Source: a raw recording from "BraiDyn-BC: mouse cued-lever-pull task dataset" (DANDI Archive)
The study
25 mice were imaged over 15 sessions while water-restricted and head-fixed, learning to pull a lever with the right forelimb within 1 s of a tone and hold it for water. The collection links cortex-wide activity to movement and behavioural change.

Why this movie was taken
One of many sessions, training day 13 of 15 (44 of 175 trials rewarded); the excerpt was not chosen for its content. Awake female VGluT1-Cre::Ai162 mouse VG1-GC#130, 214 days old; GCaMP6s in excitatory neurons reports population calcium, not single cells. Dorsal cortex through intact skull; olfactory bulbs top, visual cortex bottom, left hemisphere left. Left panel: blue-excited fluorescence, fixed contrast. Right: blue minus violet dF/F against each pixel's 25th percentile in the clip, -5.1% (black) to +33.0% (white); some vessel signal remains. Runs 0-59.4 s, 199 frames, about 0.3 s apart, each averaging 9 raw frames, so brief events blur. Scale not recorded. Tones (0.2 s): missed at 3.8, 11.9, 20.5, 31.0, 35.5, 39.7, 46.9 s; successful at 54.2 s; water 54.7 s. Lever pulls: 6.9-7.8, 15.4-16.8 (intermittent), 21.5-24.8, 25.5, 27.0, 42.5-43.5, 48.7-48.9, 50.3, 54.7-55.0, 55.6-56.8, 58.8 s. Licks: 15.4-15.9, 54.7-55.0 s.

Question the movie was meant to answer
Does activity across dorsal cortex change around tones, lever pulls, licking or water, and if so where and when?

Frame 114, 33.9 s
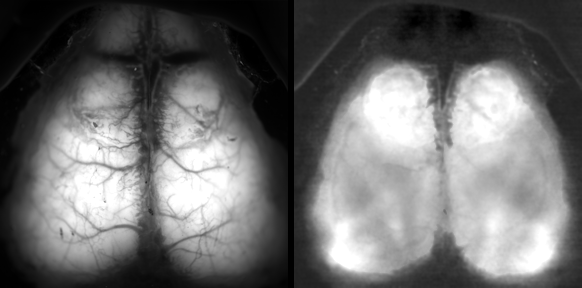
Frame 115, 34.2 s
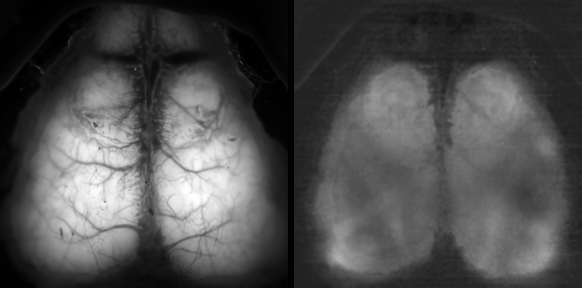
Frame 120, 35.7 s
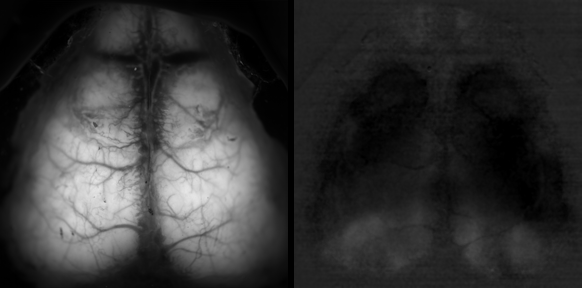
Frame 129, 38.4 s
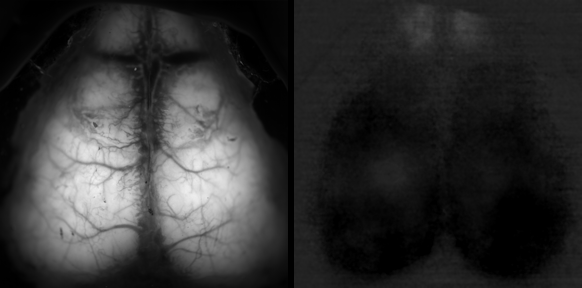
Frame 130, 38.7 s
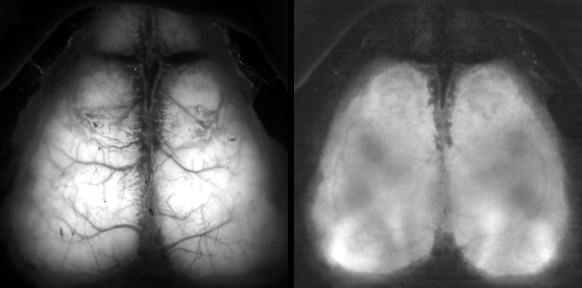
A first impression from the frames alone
Two near-identical broad synchronous bursts (33.9 and 38.7 s) with no logged action. Seen: in about one 0.3 s step almost all dorsal cortex brightens bilaterally, with the same two frontal and two posterolateral foci each time, and it dims everywhere together with no visible wave. Notes: raw GCaMP6s rises too, no lick or pull is logged and body load is low. Background does not explain them. Known: epileptiform events in some GCaMP6 lines are stereotyped within a recording but typically spare visual cortex, so these fit poorly. Inference: a global arousal or startle volley, an unmeasured face movement, or an unusual discharge. Faint outlines outside the brain in these frames leave a tiny head shift possible.

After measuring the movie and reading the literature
Brief cortex-wide flashes without a logged action
In one minute of recording almost the whole upper brain surface of a mouse lit up abruptly several times with no lever pull or lick logged, whereas in her clips from two other days all nine such abrupt surges came as she began to pull or lick, so a small unrecorded movement or arousal change is likely but an abnormal discharge is not excluded.

What is missing comes first: no face or pupil video, LFP or full-rate data were available, so the cause of these flashes is untested.

At 33.9 and 38.7 s nearly the whole dorsal cortex of this mouse brightened within one 0.3 s frame. Corrected dF/F reached 24% and 20%, with at least 99% of cortical pixels above 10%, and raw blue rose equally. Implied violet fluorescence showed no step and then dipped, as blood flow would after activity. Shift was at most 0.05 px, and the faint outlines outside the brain follow brightness. The olfactory bulb did not join in. These are neural events. Averaging nine raw frames blurs their width and order but could not create them.

The first description needs narrowing. Five abrupt bursts pass one fixed rule (14.7, 33.9, 34.8, 37.2, 38.7 s). The pair correlates at 0.78, less than other peak pairs in the clip (0.90-0.92). Frontal cortex built up before 33.9 s, not before 38.7 s.

By the same rule this mouse's other two sessions contain nine abrupt bursts, up to 20.5%, and nine of nine start within 0.5 s of a logged pull or lick. Mouse #117 gives five of six; two further mice give none. Here it is zero of five, and none of ten action onsets carries a burst. So the mouse can produce such surges in ordinary behaviour, but in this clip they are detached from every logged action.

The simplest reading, about 60%, is the same type of surge driven by arousal or by a movement that the lever and lick sensors miss. Small image shifts at five of seven off-action peaks hint at movement, though not at the two reported events. Much counts against it: faster decay than the action-locked bursts, narrow off-action peaks (p = 0.0025, classes chosen afterwards), and poor map matches for most action bursts.

Large, brief, bilateral flashes at 0.1-0.5 Hz define epileptiform events in GCaMP6 lines, the nearest paper opened. That rival stands at about 25%. Against it are strong visual involvement, at least two spatial families, a build-up, and low incidence with Slc17a7-Cre.

The source paper reports movement- and pupil-linked activity (Fig. 7 text) but, in the passages read, no such flashes. Global bilateral activity without visible movement is in print. What remains is one clip of one mouse: a new case of a known kind, to be settled by full-rate traces against the archive's face video.

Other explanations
1. Interictal-like epileptiform discharge in a GCaMP6 line (about 25%). For: large, brief, bilateral, detached from action; fast decay (a single impulse would need a decay constant of about 0.35-0.5 s or less in the averaging simulation); 5 abrupt bursts in 60 s (about 0.08 Hz) or 7 narrow peaks (about 0.12 Hz) against a published 0.1-0.5 Hz; the 0.9 s spacing of 33.9/34.8 fits a 0.5-1 s refractory period. Against: at least two spatial families in one clip, one strong in visual cortex, where published events are usually absent or small; graded sizes; build-up before 33.9 s; bursts of like size locked to action in the same mouse; low incidence with Slc17a7-Cre (1/5 with Camk2a-tTA;Ai93). Ai162 not found in the passages read. Missing tests: LFP, and width at full rate (published reference <200 ms).
2. Spontaneous bilateral fluctuation with no movement (inside the 60%): print precedent PMC6510533, amplitude not compared.
3. Startle to an unlogged stimulus (about 10%): no tone in the 2.9 s before either event; other noise untestable.
4. Motion, lamp or blood-flow artefact (about 3%): checks.
5. Projection, averaging or excerpting: averaging 9 raw frames can make a short spike look like a 0.5 s event and hides propagation; it cannot create a 20% rise. The per-pixel 25th-percentile baseline sets level, not timing. 6.8% (114) and 0.4% (130) of cortex is display-clipped, so size is slightly underestimated. One 60 s excerpt per session cannot give a rate.

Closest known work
Nearest: PMC5604087 (opened; Steinmetz 2017), large brief bilateral flashes in GCaMP6 lines, >10% dF/F, 0.1-0.5 Hz. Same: size, brevity at this sampling, symmetry, order of rate. Different: mostly anterolateral, usually weak or absent in visual cortex; shown with LFP; low incidence in Slc17a7-Cre.
PMC6510533 (opened; Shimaoka 2019): strong fast bilateral activity over the entire dorsal cortex without obvious body movement. Different: continuous fluctuations in a pre-stimulus hold, voltage and calcium, not discrete 20% flashes.
PMC13326863 (opened): spontaneous whisks of a few hundred ms with whole-body twitch and pupil dilation, represented in auditory cortex; not cortex-wide.
PMC12307678 (opened): source.
PMC6768091 (Musall 2019): could not be opened.
Left as new: only a VGluT1-Cre::Ai162 example of discrete, visual-inclusive flashes away from logged action in one clip.

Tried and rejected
Head shift as cause; outlines as motion (they follow brightness); lamp step; violet step; tone as trigger. Uniqueness of the two maps: not supported (97th percentile of frames; other peak pairs closer). Propagation: unresolvable. Prominence against width on 6 movies: cannot resolve a <200 ms event. The draft's view that this is simply the action-onset surge was weakened by the fixed-rule count (0 of 5 here against 9 of 9 on other days). Its statement that narrow off-action flashes occur in none of the other movies was wrong: one narrow peak (3.3 s, FWHM 0.48 s) and one abrupt burst (35.4 s) occur off action in mouse #117. Three searches returned no epileptiform report for neuronal Ai162; that does not show there is none.

